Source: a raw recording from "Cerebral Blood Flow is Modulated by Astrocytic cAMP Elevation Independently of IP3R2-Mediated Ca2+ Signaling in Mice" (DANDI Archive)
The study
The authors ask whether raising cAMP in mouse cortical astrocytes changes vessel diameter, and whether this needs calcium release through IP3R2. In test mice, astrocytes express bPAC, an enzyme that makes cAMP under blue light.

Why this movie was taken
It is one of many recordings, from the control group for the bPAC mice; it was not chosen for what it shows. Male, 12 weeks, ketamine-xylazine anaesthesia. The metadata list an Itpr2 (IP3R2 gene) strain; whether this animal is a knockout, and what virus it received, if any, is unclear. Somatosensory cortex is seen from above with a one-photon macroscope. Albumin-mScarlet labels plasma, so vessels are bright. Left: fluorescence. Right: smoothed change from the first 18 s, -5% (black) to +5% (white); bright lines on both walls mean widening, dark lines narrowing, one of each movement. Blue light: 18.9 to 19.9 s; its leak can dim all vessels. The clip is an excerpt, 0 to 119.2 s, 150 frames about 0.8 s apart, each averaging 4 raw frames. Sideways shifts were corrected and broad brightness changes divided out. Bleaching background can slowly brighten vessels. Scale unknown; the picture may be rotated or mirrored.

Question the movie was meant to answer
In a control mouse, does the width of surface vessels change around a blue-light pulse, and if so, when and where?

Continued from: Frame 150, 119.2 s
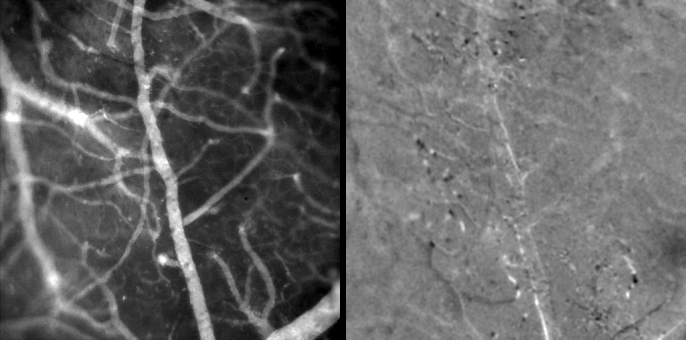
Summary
Pial arteries distribute cortical blood and veins collect it; arterial smooth muscle sets calibre, while labelled plasma and unlabelled red cells share the lumen. Here the central trunk and its oblique side branch widened and narrowed together, irregularly and by 1 to 2%, before and after the light. They narrowed near 9.6, 17.6, 26.4 and 100.8 s and widened near 15.2, 20, 30 to 35, 56.8, 67.2 and 118.4 s. The large side, oblique and corner vessels did not share this, so the trunk is probably an artery in spontaneous vasomotion. Passive stretch by blood pressure could contribute.

The shared dimming at 19.2 s fits light leak, and the cortical surface deformed and resettled at 23 to 27 s. Plasma-rich and probably red-cell-rich streams alternated in the side vessel and in a thin vessel that seems to join the large oblique one, probably a vein. A fine curved vessel lost plasma at about 61 s and did not recover. From 68 s labelled plasma spread from a point beside the trunk, possibly a small leak. Vessel identities remain provisional.

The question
Yes, widths change, but not in a way that can be tied to the pulse. The trunk ranged from -0.8 to +0.9% of its own pre-light width before the light. Around the pulse it went from -0.8% at 17.6 s through average at 18.4 s, before light onset, to +1.1% at 19.2 to 20.8 s, and was back at 21.6 s. Its side branch did the same. Later swings were as large or larger (+1.8% at 56.8 and 67.2 s, -1.0% at 100.8 s). The change is seen all along the trunk and in that branch; the three other large vessels measured show no matching change. Blue light alone can dilate surface arterioles but not veins in naive mice if strong enough (PMC5290324), so a small effect hidden in the vasomotion cannot be excluded. One pulse in one control, with uncertain genotype, cannot test cAMP or IP3R2.

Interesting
1. The trunk and its side branch keep the same time course (correlation about 0.85 after the light), while the other large vessels stay near zero. This suggests an arterial tree under shared control. I am fairly sure of the shared change, less so that smooth muscle drives it. Smooth-muscle calcium imaging with blood-pressure recording would separate active from passive changes.

2. The fine curved vessel loses about a third of its plasma contrast in some 2 s near 61 s and stays dark to the end. A short link near the corner vessel lost plasma at 22 to 24 s, regained it at 73 s and lost it again at 97 s. Stalled or packed red cells could switch fine vessels this way; transient capillary stalls occur in healthy mouse cortex (PMC12340613), mostly brief. I am confident of the steps, not of their cause. Two-photon line scans would separate flow from diameter.

3. A point beside the trunk brightens from about 68 s, spreads to a soft patch by 75 s, then fades at its centre while its margin holds. This may be focal escape of labelled albumin; a deeper vessel filling with plasma is the alternative. I am sure it appears, moderately sure it is a leak. Two-photon depth stacks with a second tracer would show whether dye lies outside vessels.

